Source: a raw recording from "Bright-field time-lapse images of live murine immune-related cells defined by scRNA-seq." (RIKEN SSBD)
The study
The depositors filmed single live mouse cells in bright field, then isolated each with an automated cell picker and profiled it by single-cell RNA sequencing, which gave its type. One set covers three cell lines (T cell, leukemia, hematopoietic progenitor); the other covers primary blood CD4+ T, CD8+ T and B cells.

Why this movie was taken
It is one of many recordings in a collection pairing label-free images with sequencing-defined cell types; it was not chosen for any event. It shows one cell assigned to the T cell line, imaged in a mixture of the three lines (inferred from the file name). No treatment, stimulus or control is recorded; medium, temperature and substrate are unknown. Greyscale transmitted light, Nikon Ti2-E, 20x objective, one focal plane; brightness is optical contrast and depends on focus, not a reporter. 30 frames, 1 min apart, 0 to 29 min. The field is a 32 x 32 µm crop, enlarged 4x (0.08 µm per pixel as shown; original 0.32), with fixed contrast and no frames dropped or averaged. The crop appears re-centred on the cell each frame (inferred), so travel across the dish cannot be read.

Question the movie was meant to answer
What do the outline, size and internal texture of this live cell look like, and do they change over 29 min?

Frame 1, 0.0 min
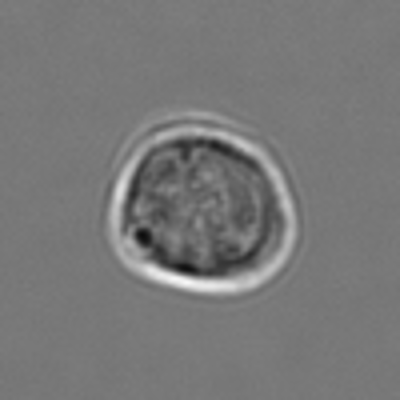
The subject is a single live cell assigned by its sequencing profile to a T cell line, so it is probably a proliferating lymphoblast. In such cells the nucleus typically fills most of the volume, leaving a thin shell of cytoplasm for mitochondria, vesicles and lipid droplets. Beneath the membrane, an actomyosin cortex sets the shape: even tension holds the cell round, while local weakening or actin assembly lets it bulge, ruffle or polarise. No stimulus is recorded, so the movie probes baseline behaviour: how stable outline, size and texture are over 29 min.

At the start the cell appears intact and mostly rounded, about 14 by 12 µm, with a continuous rim and no uropod, broad spreading or cleavage furrow. The outline is not a perfect circle; its flattened flank and blunt corners suggest uneven cortical tension or light contact with the substrate. Along one edge the rim dims and a faint second contour lies about 1.3 µm outside it, possibly a thin ruffle or shallow bleb, though a focus fringe falls at a similar distance. The mottled interior probably combines chromatin and overlying organelles. An inner dark arc sets off a smoother crescent along one side, perhaps organelle-poor cytoplasm beside the nucleus, and a short cleft on another side could be a nuclear indentation. One compact body about 1.5 µm wide lies near the membrane, possibly a lipid droplet or large vesicle; its darkness depends on focus, so its identity stays open.

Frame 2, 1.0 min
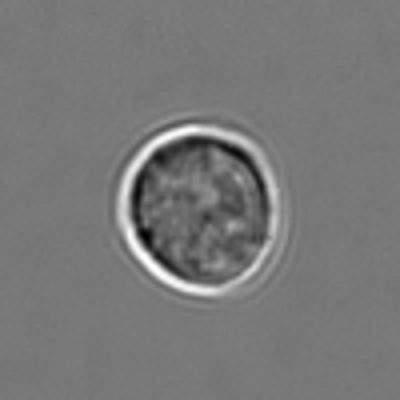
The cell draws in and rounds up within a minute. Its width falls by roughly 1.5 to 2 µm while the perpendicular dimension barely changes, so the blunt corners soften and the outline becomes nearly circular, apart from an oblique straighter flank. Actomyosin tension pulling back a low bulge would fit this speed. The smooth crescent, which looked like organelle-poor cytoplasm, is no longer distinct, as expected if that cytoplasm was redistributed. A smaller projected area need not mean lost volume, because the cell could have become taller.

The alternative is that a loosely attached cell rolled or shifted in focus: the mottling is rearranged throughout, the nuclear-like cleft is no longer clear, and the rim contrast is stronger. The compact body is now probably the dark patch against the membrane on the same flank, which argues against a large rotation. Contraction and a modest tilt may both contribute. The edge stays continuous, with no blebs or furrow.

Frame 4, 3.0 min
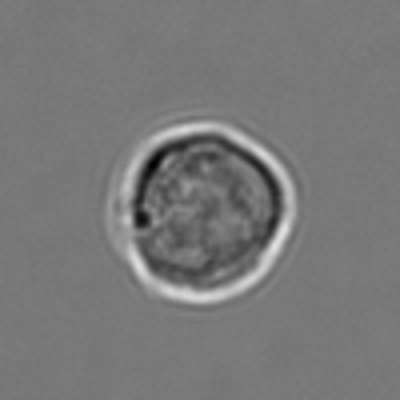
The cell reverses its brief rounding and pushes its edge out again, so the contraction at 1 min was part of a fluctuation rather than lasting rounding such as mitotic entry. The outline widens by roughly 1 µm across both axes and becomes angular. First one flank develops a corner and a shallow dent; a minute later the corners have shifted, and a faint lobe about 1 µm deep extends beyond the opposite edge, beside the compact body, where the rim is interrupted.

Shape changes that move around the edge within a minute suggest a live, uneven cortex, with local actin-driven ruffling or small bulges where the cortex yields. The faint lobe could be a thin ruffle or a shallow bleb lying out of focus. Part of the apparent enlargement may come from flattening or focus.

The compact body is now crisp and round, about 1.3 µm wide. It shifted along the membrane and partly back, so the cell probably rocked or carried it locally rather than rolled steadily.

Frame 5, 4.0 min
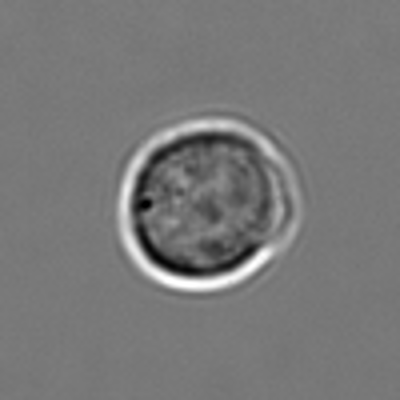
The cell pushes out a new, clearer lobe opposite the compact body, while the earlier faint lobe disappears and its flank regains a smooth, closed rim. The new lobe spans roughly 7 to 8 µm of the edge and stands about 1 to 1.5 µm beyond the main body. It is smooth, lacks the mottling of the interior, and has a thin outer edge, with the former body contour still visible at its base.

This looks most like a shallow bleb: in other cells, cortical tension pressurises the cytoplasm, and membrane lifts where the cortex weakens or detaches. The rest of the cell becoming rounder and slightly shorter fits tension driving fluid into the weak spot. A broad actin-driven ruffle could look similar, since neither actin nor the lobe's growth is resolved.

The compact body shifts only about 1 µm along its original flank, so in-plane rotation did not carry the old lobe across. The cell more probably switched its site of protrusion.

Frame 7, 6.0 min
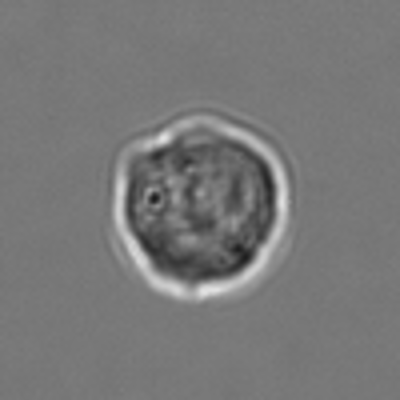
The cell's edge activity continues but breaks into several smaller sites, with no lasting front. By 5 min the separate lobe has gone and its flank is closed by a continuous rim. A smooth crescent, poor in texture, lies inside the neighbouring edge, and across the cell from it a faint second contour stands about 1.4 µm outside a dimmed rim. By 6 min the crescent is indistinct, and the cell has grown by about 1.3 µm along this axis, reaching the size that the faint contour outlined. A low, clear-capped bulge now stands there, about a quarter turn from the old lobe, with a notch beside it and another small dent on the opposite edge. Contents pushing into a thin bleb or ruffle would explain this sequence, although a new bulge at the same place would look alike.

Loss of a lobe within about a minute fits the bleb reading: in other cells, actin re-forms under the lifted membrane and myosin pulls it in, and blebs in T cells with weakened actin grow in about 19 s and retract in about 32 s [PMC7028084]. Unmanipulated T cells in that study did not bleb, so a ruffle remains possible. One-minute sampling cannot show whether a single bulge travelled around the edge or new ones formed.

The compact body fades at 5 min, then a crisp, ringed spot, probably the same body, appears about 1 µm farther from the rim. It may have moved inward, or tilt and focus may have changed.

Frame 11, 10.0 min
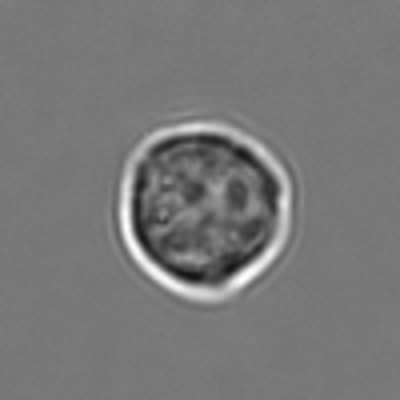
The cell calms its edge into low, shifting corners and dents, with no distinct lobe and no lasting front. The capped bulge and its notch are gone by 7 min, and a shallow dent marks the flank opposite the compact body at 8 min. By 9 min the dent smooths out and the cell narrows by about 1.4 µm, while a pale, faint margin remains outside the rim beside the compact body. The body of the cell may have drawn in from under a thin ruffle or bleb there, although a focus fringe could add to it. By 10 min part of this width returns, and the formerly dented flank is straight between two new corners. Such reversals suggest cortical tension being locally redistributed, though rocking could contribute.

Beneath this changing edge, two or three smooth dark patches, roughly 1.5 to 2.5 µm across, can be followed from 7 min and sharpen by 10 min. They may swing by 10 to 20 degrees at 9 min, but by 10 min the texture again lines up with that at 7 min. They could be nucleoli, often prominent in proliferating lymphoblasts, or dense chromatin. Their persistence argues against the cell rolling over in this interval.

The compact body turns from dark to bright at 9 min, then mixed, while staying on its flank. This fits a refractile droplet or vesicle shifting through focus, so its earlier fading need not mean loss or inward transport.

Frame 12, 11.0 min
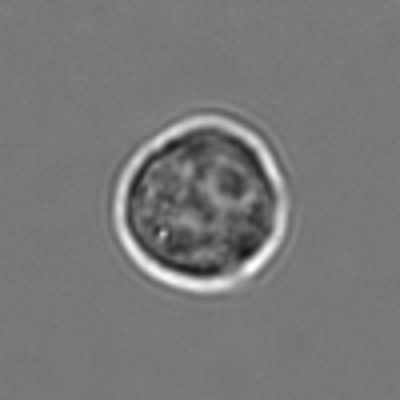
The cell turns its contents as a group while its edge reshapes. The compact body shifts about 1.4 µm along its flank, while two of the nucleolus-like patches on the far side move the opposite way across the field. Both shifts fit a turn of about 15 to 20 degrees, so the whole cell or its nucleus probably swivelled, as a loosely attached cell could. The fainter central patch and much of the mottling also change, so a slight tilt or focus shift probably adds to this.

Rotation alone does not explain the outline. A broad dome now rises on the edge away from the compact body, with straightened flanks beside it, while the corners at 10 min soften. Overall dimensions hardly change, so the cortex probably redistributed tension rather than contracting as a whole. The dome keeps a closed rim and no separate base contour, so it resembles a low bulge more than the clear bleb-like lobe at 4 min.

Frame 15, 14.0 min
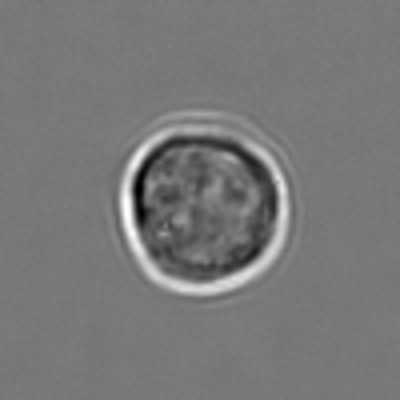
The cell keeps remodelling its edge without settling on a front, but the turn seen at 11 min does not continue. The interior texture holds its orientation from 11 to 14 min, and the ringed nucleolus-like patch keeps its place. The compact body stays on its flank: it slips about 1 µm along the edge by 13 min and back by 14 min, so it probably moves locally. Both structures blur at 12 min, sharpen at 13 min and soften again, so the cell probably bobs or tilts through focus, and this limits any reading of texture.

The dome softens as the cell rounds at 12 min, sharpens into a blunt peak at 13 min, then flattens. Its return at the same place suggests a cortical region that yields repeatedly, though rocking could do the same. At 13 min the cell is also slightly narrower, by about 0.5 µm, and carries a low, pale bulge beside the compact body, gone by 14 min.

At 14 min the rim over the flattened dome dims, and a contour almost as strong as the rim itself lies about 1.2 µm outside it. It is stronger than the usual fringe, so a shallow bleb or thin ruffle is likely, although the spacing is also that of a focus fringe.

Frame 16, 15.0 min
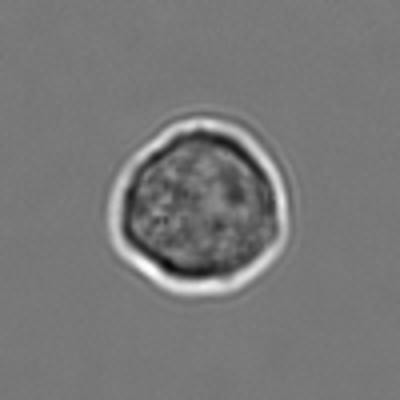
The cell breaks its rounded outline into a polygon, with straightened flanks meeting at blunt corners. The flank beside the compact body pushes out, widening the cell by roughly 1 µm. The body and the nucleolus-like patch opposite keep nearly the same spacing, so this looks like local widening rather than a turn. Cortex that yields at corners and stays taut between them would give this shape, although flattening or light contact with the substrate could contribute.

The dome also rises again where it stood at 11 and 13 min, with a closely similar outline and now a tiny notch at its top. This further supports a region that yields repeatedly. The faint outer contour seen at 14 min is no longer distinct, but the cell has lengthened there by only about 0.3 µm, far less than the 1.2 µm gap. The supposed bleb or ruffle was therefore mostly withdrawn rather than filled, or the contour was partly a focus fringe that disappeared.

The mottling is finer around the compact body, and a small dark spot appears centrally, probably because different layers came into focus.

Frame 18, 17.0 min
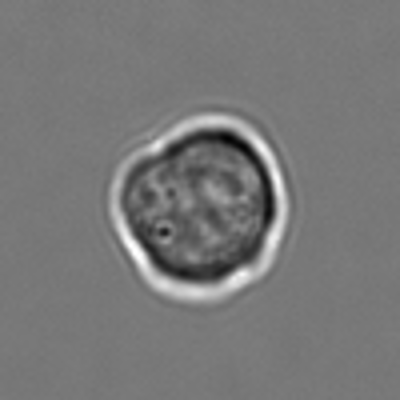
The cell first rounds up, then indents its edge in two places. At 16 min most corners soften and the cell narrows slightly, leaving one corner near the compact body. By 17 min this corner has widened into a low lobe bounded by a new dent, while a smaller shoulder and notch form on the nearly opposite edge. The cell also lengthens by roughly 0.5 to 1 µm. Local cortical contraction at the dents, pushing cytoplasm into softer neighbouring regions, would explain this. The lobe contains texture and small dark spots, so it looks more like a cytoplasm-filled bulge than the clear lobe at 4 min.

Opposed dents could suggest a cleavage furrow, but these are shallow and appear in only one frame, and no separating chromosome masses are visible.

The nucleolus-like patch sharpens, then fades, nearly in place. The compact body is bright and indistinct, then crisp, dark and ringed about 2 µm away, if it is the same body. A neighbouring dark spot barely moves, which argues for local displacement or refocusing over whole-cell rotation.

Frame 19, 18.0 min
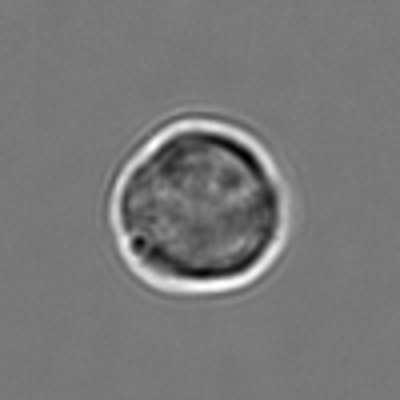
The cell releases both dents and becomes more compact, shortening by about 1 µm while its width hardly changes. The low lobe merges into the main outline, and only straightened flanks and blunt corners mark the former dents. Reversal within a minute argues against a cleavage furrow and fits brief, local cortical contractions that relax as tension evens out.

The flank beside the compact body, flat at 17 min, now bows outward slightly. A small pale wedge separates its rim from the darker inner contour, so the cortex may be yielding there in a shallow bulge. The compact body, if it is the same one, sits about 2 µm farther out, against the rim at the edge of this bulge. Cytoplasm flowing into the bulge could have carried it, although local tilt could give the same projected shift. The nucleolus-like patch on the far side stays nearly in place, arguing against a whole-cell turn, while the finer mottling softens, probably with focus.

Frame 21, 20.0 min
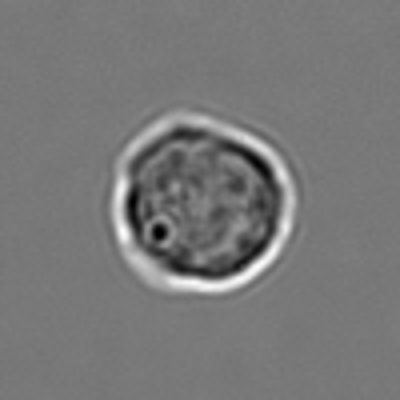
The cell first smooths its edge, then makes it angular again, still without a lasting front. At 19 min its outline is smoother and about 0.7 µm wider, with a slight step on the far flank. By 20 min that step has gone, and straight flanks meet at a blunt peak away from the compact body. Shifting cortical tension with local yielding remains the likeliest cause.

The bulge beside the compact body flattens at 19 min. By 20 min a pale, texture-poor cap lies outside the darker inner contour there, about 1 µm deep and probably a shallow bleb or thin ruffle.

The compact body moves inward at both steps, nearly 2 µm in total, and ends crisp and ringed. It kept moving inward as the cap formed, which weakens the 18 min idea that flow into a bulge carries it. Between 19 and 20 min the nucleolus-like patches turn together by about 20 degrees around the cell, while the compact body stays at nearly the same angle on its flank. The nucleus therefore probably swivelled inside the cell, or the cell turned while the body slipped the other way. Cytoplasmic flow, transport or local tilt could have moved the body inward.

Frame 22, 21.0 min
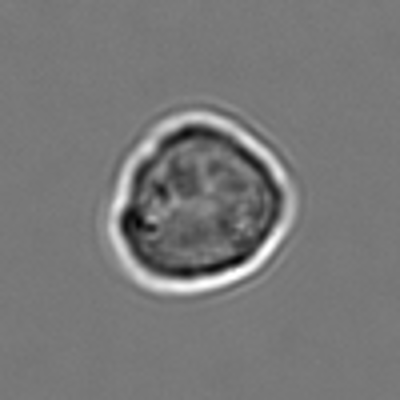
The cell fills in the pale cap and becomes a rounded triangle. The inner contour beside the compact body moves outward by about 1 µm, and grey, textured contents now occupy the space behind a continuous rim, while the overall size hardly changes. This fits body contents flowing into a shallow bleb or ruffle rather than the cap being pulled back, although refocusing could also restore the rim. The neighbouring flanks flatten or draw in slightly, one with a small notch, so cortical tension there may have helped drive the flow.

The compact body loses its clean ring and becomes a dark smear joined to the rim, probably less than about 1 µm farther out. It shifts sideways to the filled cap rather than into it, so it gives little support to being carried by that flow. The nucleolus-like patch blurs nearly in place as other dark patches appear, suggesting a slight tilt or focus change rather than an in-plane turn.

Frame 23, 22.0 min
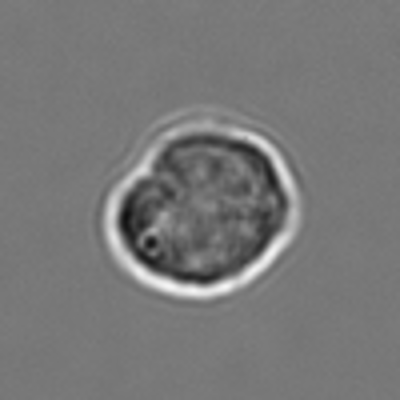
The cell pinches its edge beside the compact body, marking off a broad, rounded lobe. The tiny notch at 21 min becomes a cleft up to about 1 µm deep and sits roughly 1 µm closer to the body. Local cortical contraction, with cytoplasm pushed into the neighbouring softer flank, would explain this. The lobe contains texture, so it is a cytoplasm-filled bulge rather than a clear bleb. A shallow dent on the far flank again gives an opposed pair, but no separating chromosome masses support a cleavage furrow.

The triangle's peak also flattens, though the cell's length across it barely changes. A faint contour now lies about 1.4 µm outside this edge, beyond where the peak stood, so it was not left behind by a retreating edge. The rim beneath it dims, which would fit a new thin bleb or ruffle, but the contour is only modestly stronger than an ordinary focus fringe at that distance.

The compact body is crisp and ringed again, roughly 1 µm farther along its flank. Neither the far corner nor the nucleolus-like texture shows a matching turn, so local displacement or tilt is likelier than whole-cell rotation.

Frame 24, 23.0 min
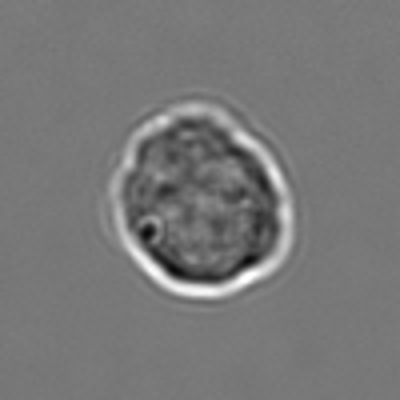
The cell fills out to the place of the faint outer contour seen at 22 min and opens the cleft, so the lobe beside the compact body merges back into the main outline. Textured contents now reach a continuous rim where that contour lay, lengthening the cell by roughly 1 to 1.5 µm while it narrows by about 1 µm. This favours the reading of that contour as a real thin bleb or ruffle, but does not prove it, because a fresh bulge could have formed at the same place between frames. Cortical tension along the narrowing flanks probably helped push body contents into the soft region, as suggested for the cap at 21 min.

Only a shallow step remains of the cleft, again arguing against a furrow. The dent on the far flank persists and sharpens slightly beside a new corner, so contraction probably continues there.

The compact body moves less than about 1 µm, now against the rim, and a dark patch near the former cleft stays nearly in place, so whole-cell rotation is unlikely to explain the new shape.

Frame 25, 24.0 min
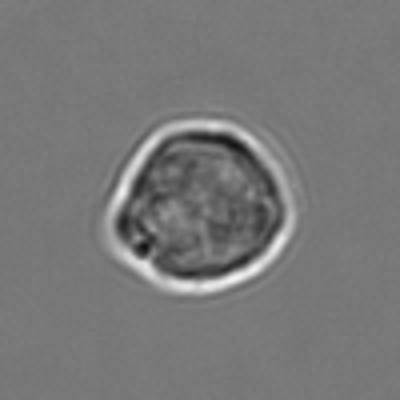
The cell pulls its newly filled peak back in and spreads sideways, becoming a broad, rounded polygon. It shortens by roughly 1.5 µm and widens by about 0.5 µm, so cortical contraction across the peak probably pushed contents toward the sides. The retracted edge has a smooth, closed rim, with a pale, texture-poor band just beneath it. This reversal fits a cortex that re-formed after the bleb-like expansion and then contracted, although tilt or rounding in depth could also shorten the outline.

The step beside the former cleft has nearly gone, and the opposite dent has smoothed out beside a blunt corner. Neither became a furrow, so the contraction proposed there at 23 min was also transient.

A corner now bulges beside the compact body, with a small notch at its base. The body, now irregular and without a clean ring, sits about 1 µm away against the rim. A dark patch nearby shifts by about 1 µm in a similar direction, suggesting local cytoplasmic displacement or tilt.

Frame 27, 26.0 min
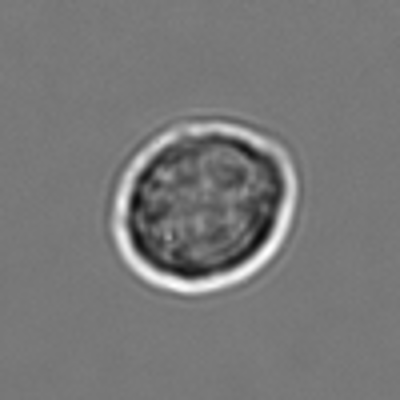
The cell smooths its outline without becoming rounder. It draws in the corner beside the compact body, losing roughly 1 µm of width at 25 min, and by 26 min is a smooth, slanted oval. The long axis stays near 13.5 µm while the short axis shrinks by about 0.5 µm, leaving the cell some 17% longer than wide. The corner and its basal notch are gone, so this local yielding was as brief as the earlier ones. Contraction across the short axis would explain the shape; the stronger rim contrast could mean a taller cell or simply a focus change.

Tension is still uneven on the far side, where a low shoulder rises at 25 min beside a shallow dent. A pale arc inside the shoulder gives way to grey texture by 26 min while its outline persists, as if cytoplasm filled a shallow bulge.

The compact body is crisp and dark at 25 min, nearly in place, then can no longer be identified with confidence. A bright speck and a small dark spot lie about 2 to 3 µm away, so it may have moved or left focus. New fine contours and a nucleolus-like patch near the shoulder also suggest a tilt or focus shift.

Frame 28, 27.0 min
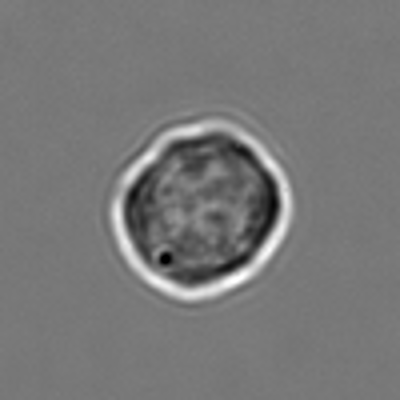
The cell breaks its smooth oval into an angular outline, so the smooth edge at 26 min was another brief pause. On the far side, the shoulder that appeared to have filled with cytoplasm draws in by about 1 µm to a nearly straight flank, and the oval's long axis shortens by roughly 0.6 to 0.8 µm. A new dent, somewhat under 1 µm deep, forms about a quarter turn away, beside a low bulge that extends the cell by about 0.6 µm in that direction. Local contraction at the dent and former shoulder, pushing contents into softer cortex between them, would explain this, though tilt may contribute.

A crisp, ringed compact body, about 1 µm wide, is visible again, roughly 1 to 2 µm from the small spot and bright speck seen at 26 min. This is probably the earlier body, lost from view by defocus rather than dissolved or expelled. The patch near the shoulder is no longer clear while others appear; with the blunt end beside the body nearly fixed, tilt or refocusing is likelier than a simple in-plane turn.

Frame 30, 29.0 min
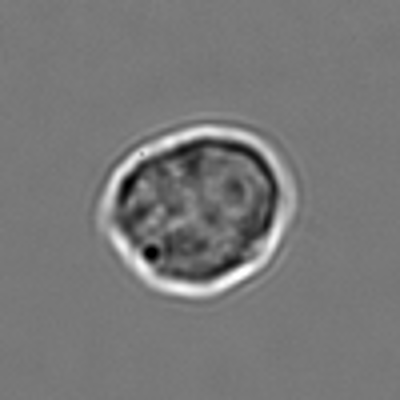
The cell erases the 27 min dent and redirects its bulging, ending the movie still without a lasting front. By 28 min that flank is smooth, while the edge beside the compact body straightens into a blunt corner. By 29 min the cell is about 1 to 1.5 µm wider and nearly 1 µm shorter than at 27 min. Faint, pale margins lie outside two nearly opposite edges, and a pale wedge sits inside another corner. Cortical contraction across the short axis, pushing cytoplasm toward softer sides, would explain this; the margins may be thin blebs or ruffles, although flattening or focus could contribute.

The compact body stays crisp but shifts about 1 µm to the rim. A ringed, nucleolus-like patch sharpens on the far side, probably through refocusing.

Over 29 min the cell keeps a continuous edge and broadly similar size, with no division. One slower change outlasts the flickering edge: from 21 min the outline stays 10 to 17% longer than wide, mostly along a line through the compact body's flank, after averaging about 5% between 2 and 20 min. This could be weak polarisation, uneven flattening or tilt, and the first frame was equally elongated, so it is no proof of a front. The baseline is otherwise restless: brief, reversible bulges and dents, with changes in texture partly reflecting tilt and focus.

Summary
A T cell line cell's shape is probably set by its actomyosin cortex. Tension holds the cell round, contraction indents the edge, and weak regions let contents push outward. Here that balance kept shifting without producing a lasting front. The cell rounded at 1 min, re-expanded by 3 min and raised a clear, bleb-like lobe at 4 min, lost by 5 min. A faint outer contour at 5 min was followed by a capped bulge at 6 min. Low corners and dents followed from 7 to 10 min, with a dome returning at 11, 13 and 15 min. Paired dents at 17 min were released by 18 min. A pale cap at 20 min and an outer contour at 22 min were each followed by textured contents a minute later. From 21 min the cell stayed slightly elongated, as a smooth oval at 26 min and angular at 29 min.

A compact body, possibly a lipid droplet or vesicle, stayed mostly near one flank, and a nucleolus-like patch recurred on the opposite side. The interior turned by about 15 to 20 degrees at 11 min and by about 20 degrees the other way at 20 min, when the compact body did not follow, so net rotation was small. The myosin, actin and organelle identities are inferred.

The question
The movie answers this partly: clearly for outline, fairly for projected size, poorly for texture. The outline is continuous and near-round but changes within minutes: uneven at 0 min, polygonal at 10 and 15, dented at 17, elongated at 23, oval at 26, wide and angular at 29. Local bulges and dents are usually gone or moved a minute later. Slower than these, the outline went from about 5% longer than wide (2 to 20 min) to 10 to 17% (21 to 29 min), mostly along one axis; the first frame was equally elongated. Projected size stays broadly similar, roughly 13 to 16 µm across including the rim, with an area inside the rim of about 105 to 126 µm², least at 1 min and greatest at 23 min. Volume cannot be read from one plane. The interior is mottled, with the compact body and larger dark patches (10 and 29 min best). It changes repeatedly, but focus and tilt contribute, so no lasting remodelling can be claimed. Another T cell line cell in the collection also bulged and dented, while a leukemia line cell put out long processes; single cells cannot define a type.

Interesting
1. Clear margins sometimes seem to fill with contents a minute later (5 to 6, 20 to 21 and 22 to 23 min), but others vanished unfilled (0 to 1 and 3 to 4 min) or mostly so (14 to 15 min). Over the whole movie, margins did not predict growth at their site. Confidence in a two-step expansion is low: blebs in actin-weakened T cells come and go in under a minute [PMC7028084], and focus fringes lie at the same distance. Film membrane and F-actin markers every few seconds in several planes, then inhibit myosin II or Arp2/3.

2. The edge away from the compact body yields repeatedly (11, 13, 15 and perhaps 20 to 23 min), with closely similar outlines at 11, 13 and 15 min, suggesting a weak cortical region. Confidence is low, since other parts of the edge also bulged, no preferred site stood out overall in 30 frames, and rocking contributes. Image ezrin and myosin, and map bulges relative to internal landmarks over longer recordings.

3. The compact body and nucleolus-like patch largely keep opposite sides while the outline changes, and the late elongation points toward the body's flank. Internal order may outlast outer shape, or mark a weak axis. Confidence is fairly good for their persistence and low for polarity or identity. Stain lipid, lysosomes, nucleoli and the centrosome in three dimensions, and follow more cells for longer.

